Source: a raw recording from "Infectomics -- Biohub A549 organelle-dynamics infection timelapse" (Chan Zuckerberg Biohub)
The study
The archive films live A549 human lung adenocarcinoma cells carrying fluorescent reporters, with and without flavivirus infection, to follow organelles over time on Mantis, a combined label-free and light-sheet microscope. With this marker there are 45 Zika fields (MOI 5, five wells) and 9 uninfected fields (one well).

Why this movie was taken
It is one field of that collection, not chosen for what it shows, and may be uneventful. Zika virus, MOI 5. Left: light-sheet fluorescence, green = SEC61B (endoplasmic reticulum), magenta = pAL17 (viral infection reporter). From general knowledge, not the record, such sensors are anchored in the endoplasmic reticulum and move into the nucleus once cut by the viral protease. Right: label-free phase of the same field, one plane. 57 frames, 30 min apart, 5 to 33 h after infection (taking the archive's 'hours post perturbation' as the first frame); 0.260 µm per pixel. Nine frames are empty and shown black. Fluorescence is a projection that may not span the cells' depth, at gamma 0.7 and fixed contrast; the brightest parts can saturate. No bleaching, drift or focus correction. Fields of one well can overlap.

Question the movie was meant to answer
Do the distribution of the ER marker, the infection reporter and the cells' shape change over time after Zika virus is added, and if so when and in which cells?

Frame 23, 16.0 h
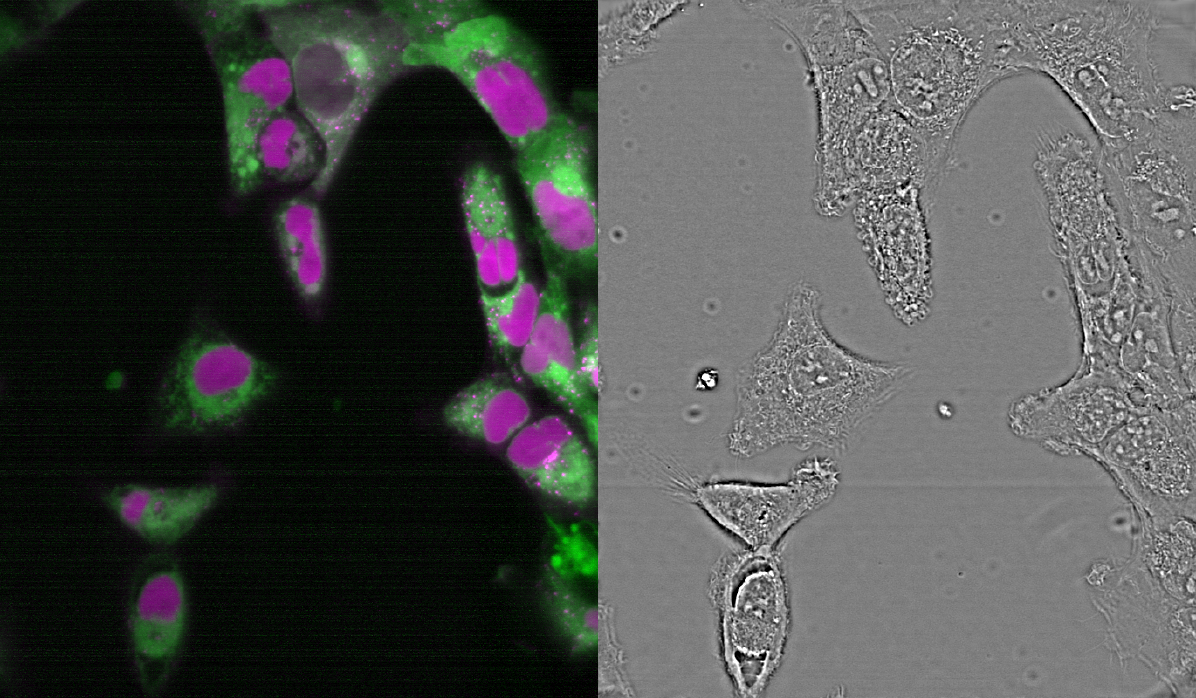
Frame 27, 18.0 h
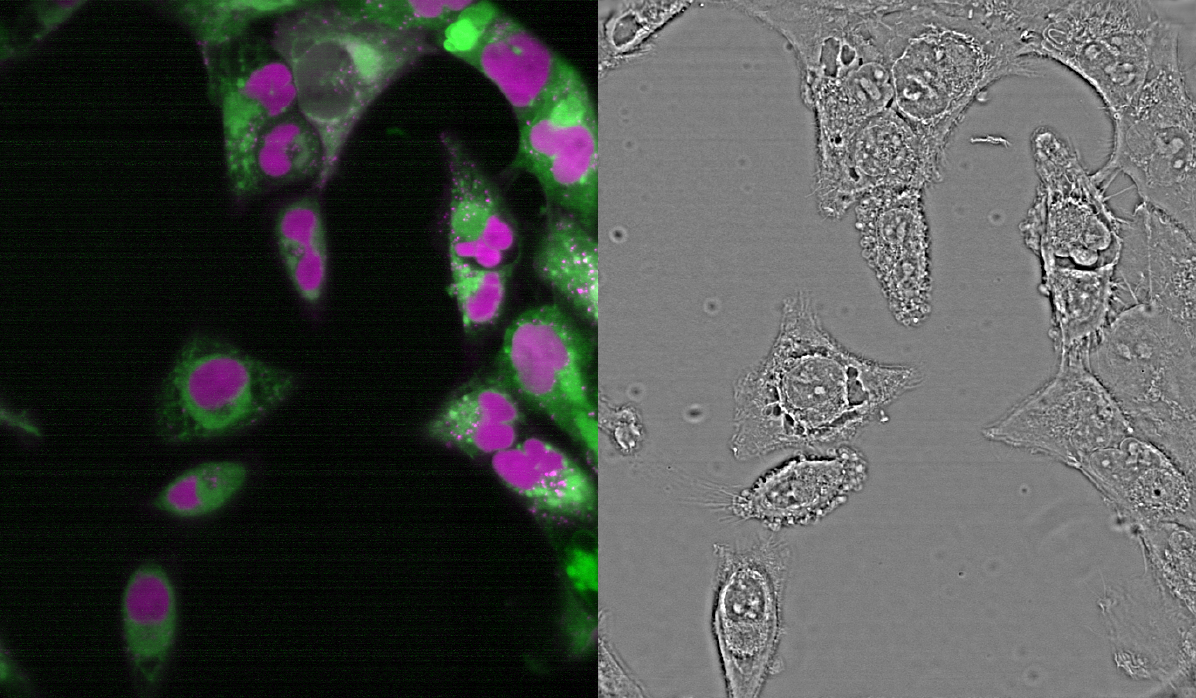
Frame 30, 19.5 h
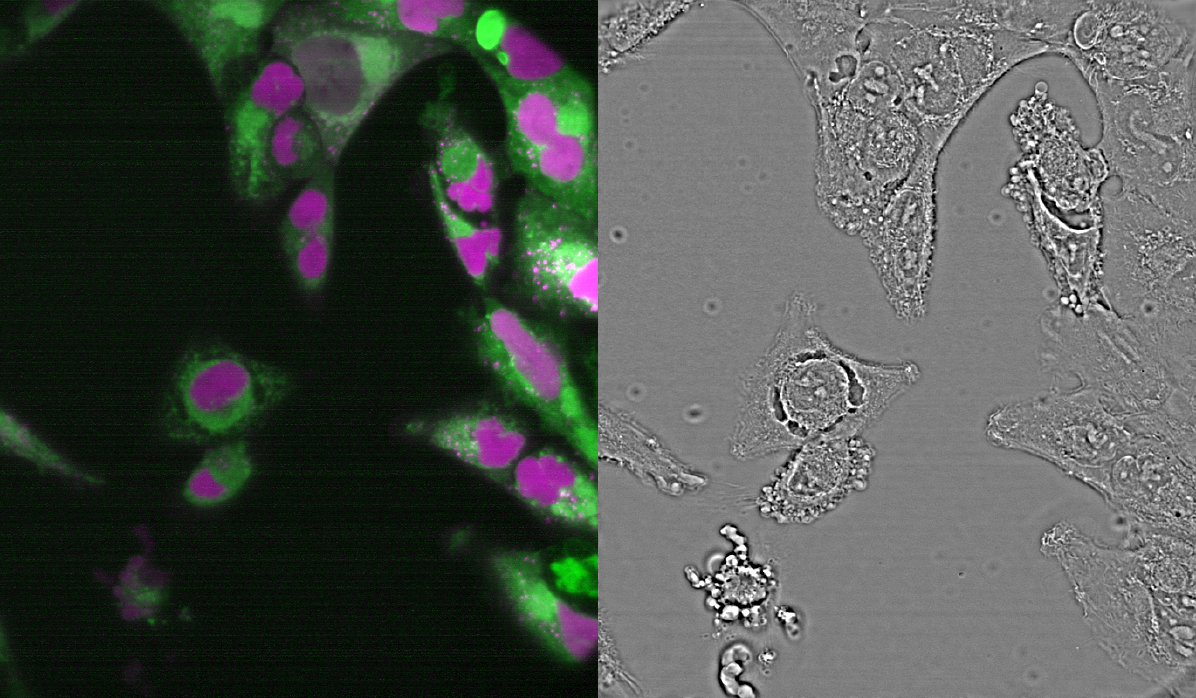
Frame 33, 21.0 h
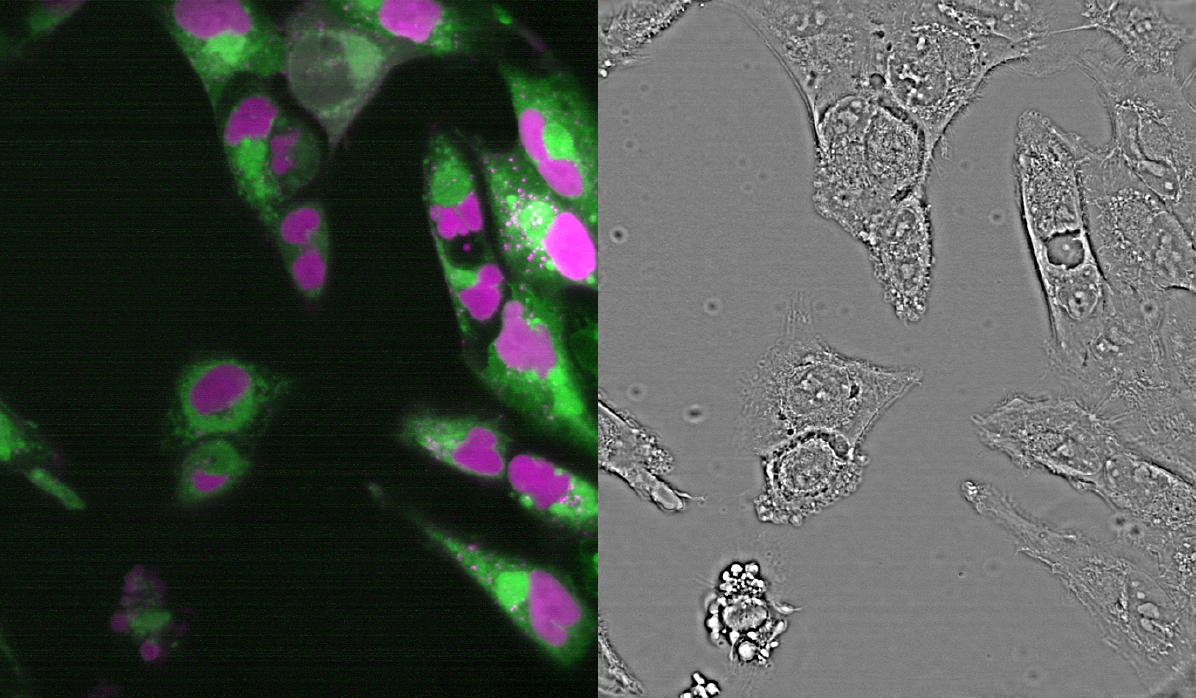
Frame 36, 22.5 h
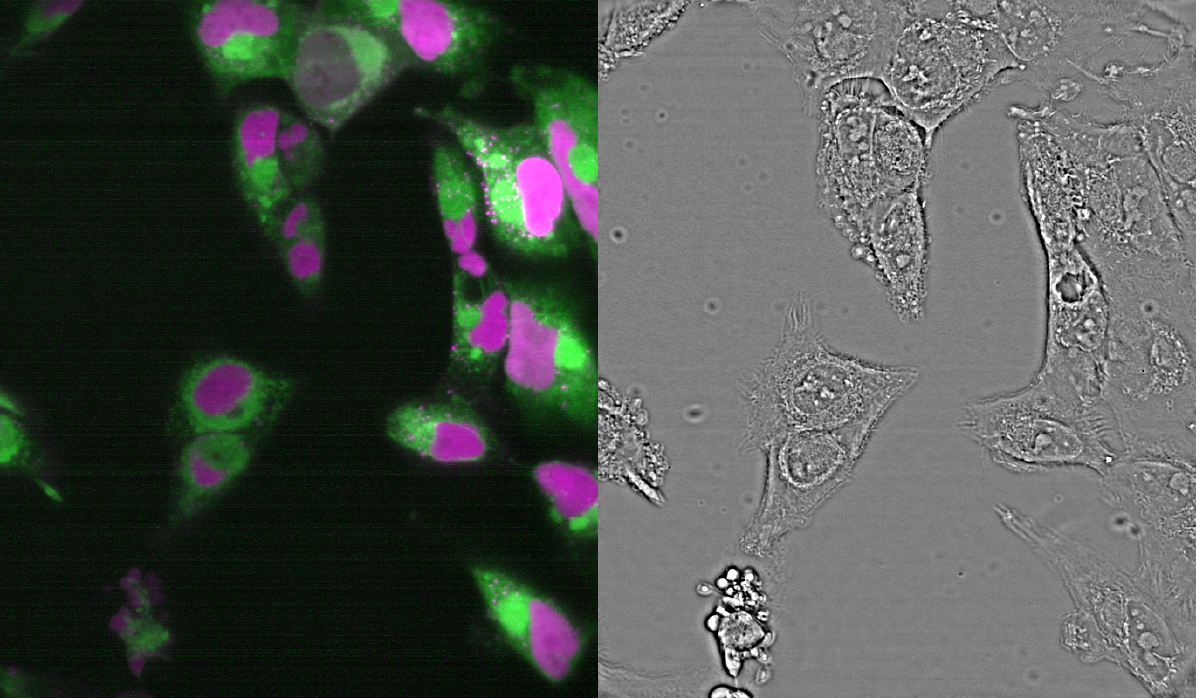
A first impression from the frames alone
An interphase nucleus empties of pAL17 without mitosis, partly refills about 8 h later, then draws out a lobe with a different pAL17 level. Seen: from 15 to 16 h the nucleus drops to about the level of its cytoplasm while its outline stays intact and it does not round. It stays pale until about 22 h and regains signal by 24 h. From about 25.5 to 29 h a smooth, even lobe extends from it, differing in brightness from the darker, irregular upper part. Known: soluble nuclear proteins leak out when the envelope ruptures, and repair usually takes minutes to an hour or so, much less than 8 h. Inference: there was a long or repeated rupture, or a reversible import block. The even lobe could be a chromatin-poor nuclear hernia filled with soluble reporter, or a thin part of the nucleus beneath the ER mass. The background explains neither the loss nor the recovery.

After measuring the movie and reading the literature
One infected cell's nucleus empties and partly refills
In one Zika-exposed cell, the nucleus lost about three quarters of its reporter protein within two hours without dividing, regained just over half of the original level by about 8 hours later, and then grew a smooth pocket before the cell disappeared.

What could not be tested comes first. There is no DNA, lamin or rupture marker, no z-stack, and uninfected nuclei hold too little reporter to show a leak. The finding is one cell; the same search found none in three other infected fields, and it detects only sharp falls in bright, slow nuclei.

The observation itself is clear. A nucleus in the upper group fills with reporter until 13-15 h, while an ER mass grows beside it and dents it. It then loses 63% of its signal in 1 h and 75% in 2 h. It does not divide: nucleoli, outline and ER rim remain. SEC61B over the nucleus and the adjacent nucleus hardly change, so a global focus or brightness change does not explain it. Projection adds overlying signal and cannot dim a nucleus fourfold; it could affect the smaller later changes and the lobe's brightness.

Whether the protein passed into the cytoplasm is less certain than the pictures suggest. The cell turns from green to grey-pink, and red relative to green rises at three of three points, but green also falls, and absolute red rises clearly at only one of four points, transiently. The reporter total was not measured.

The nucleus stays pale for hours and recovers between 22 and 23.5 h to 57% of its earlier level, with a nuclear/cytoplasmic ratio above 3. The neighbour fluctuates then too; relative to it, the nucleus still rises from 0.24 at 17.5 h to 0.62 at 23.5 h. A dip at 20.5 h is shared with the neighbour, so a second leak is not shown.

From 25 h a smooth lobe grows out, with a SEC61B rim and a featureless interior in phase. It looks like a chromatin-poor hernia, but SEC61B is also higher there, and chromatin was not imaged. The cell is gone by 30 h.

Envelope rupture with resealing fits best, at about 0.65. Reversible pore failure, about 0.25, has specific support because Zika infection reduces several nucleoporins. Cause is untested: many cells carry an ER mass without a detected emptying.

The nearest work opened films spontaneous ruptures in lamin-deficient cells, with a slow recovery class of 67 ± 43 min. The first reader's limit of about an hour is too strict, though this case is slower. The reporter principle is published for live dengue infection. No paper accompanies the record. Eight searches showed no filmed leak-and-refill in flavivirus infection; what is new is this single setting, course and lobe.

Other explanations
1) Reversible pore or import failure, about 0.25. For: 2 h decline, no visible tear, nucleus not shrunken, weak absolute cytoplasmic gain; Zika infection reduces TPR, Nup153 and Nup98 (PMC7354628). Against: sudden onset, adjacent nucleus unchanged, later recovery. 
2) Reporter degradation or reduced supply, about 0.05. For: cytoplasmic gain not quantitative. Against: red/green rises and the nucleus later refills. 
3) Projection, focus or an overlying cell, about 0.03. For: puncta over the nucleus at frames 26 and 32-34. Against: overlay adds light and cannot dim a nucleus 4-fold; SEC61B flat, nucleoli still sharp in phase. 
4) Mitotic entry and slippage, about 0.02. Against: nucleoli and outline persist. 
Lobe as a thin, chromatin-containing nuclear part, about 0.25: SEC61B is higher there and brightness differs little at first. Hernia or bleb about 0.75: it grows away from the ER mass and is featureless in phase.

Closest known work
Nearest opened: PMC4962089 (passages), spontaneous repetitive interphase ruptures in lamin A/C-deficient cells with an NLS reporter. Same: sudden loss, slow refill (mean half-recovery 54 ± 44 min, slow class 67 ± 43 min, longer in repeatedly ruptured nuclei). Differs: no virus, faster recovery. Left as new: only the setting (one Zika-exposed cell), the roughly 8 h course and the later lobe. 
PMC7354628 (opened, passages): dengue and Zika alter nucleoporins, EM suggests loss of envelope integrity. Same: compromised nuclear barrier. Differs: no live leak-and-refill in the passages read. 
PMC9640912 (opened, passages): ER-anchored, protease-released NLS reporter with ER marker, live dengue infection. Same reporter principle. Differs: translocation only in the passages read. 
PMC11888350 (not opened; abstract): nuclear blebs with decreased DNA density. Same: bleb type. Differs: no infection. 
PMC13288479 (not opened; abstract): asymmetric clustering of Zika replication vesicles beside A549 nuclei. Same: juxtanuclear mass. Differs: abstract mentions no rupture. 
PMC9305274 (not opened; abstract): review listing nuclear rupture with SARS-CoV-2; different virus.

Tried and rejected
Overlap linking gave mostly moving cells; a best-shift search failed its positive control by matching the adjacent full nucleus. SEC61B template matching found the main event and was used. An imageio import failed. A second leak at 20.5 h, stated in my first draft, is withdrawn because the neighbouring nucleus dips too. Fixed cytoplasm points are limited: the cell moves, and the lower ones touch perinuclear puncta. Conservation of reporter was not measured.

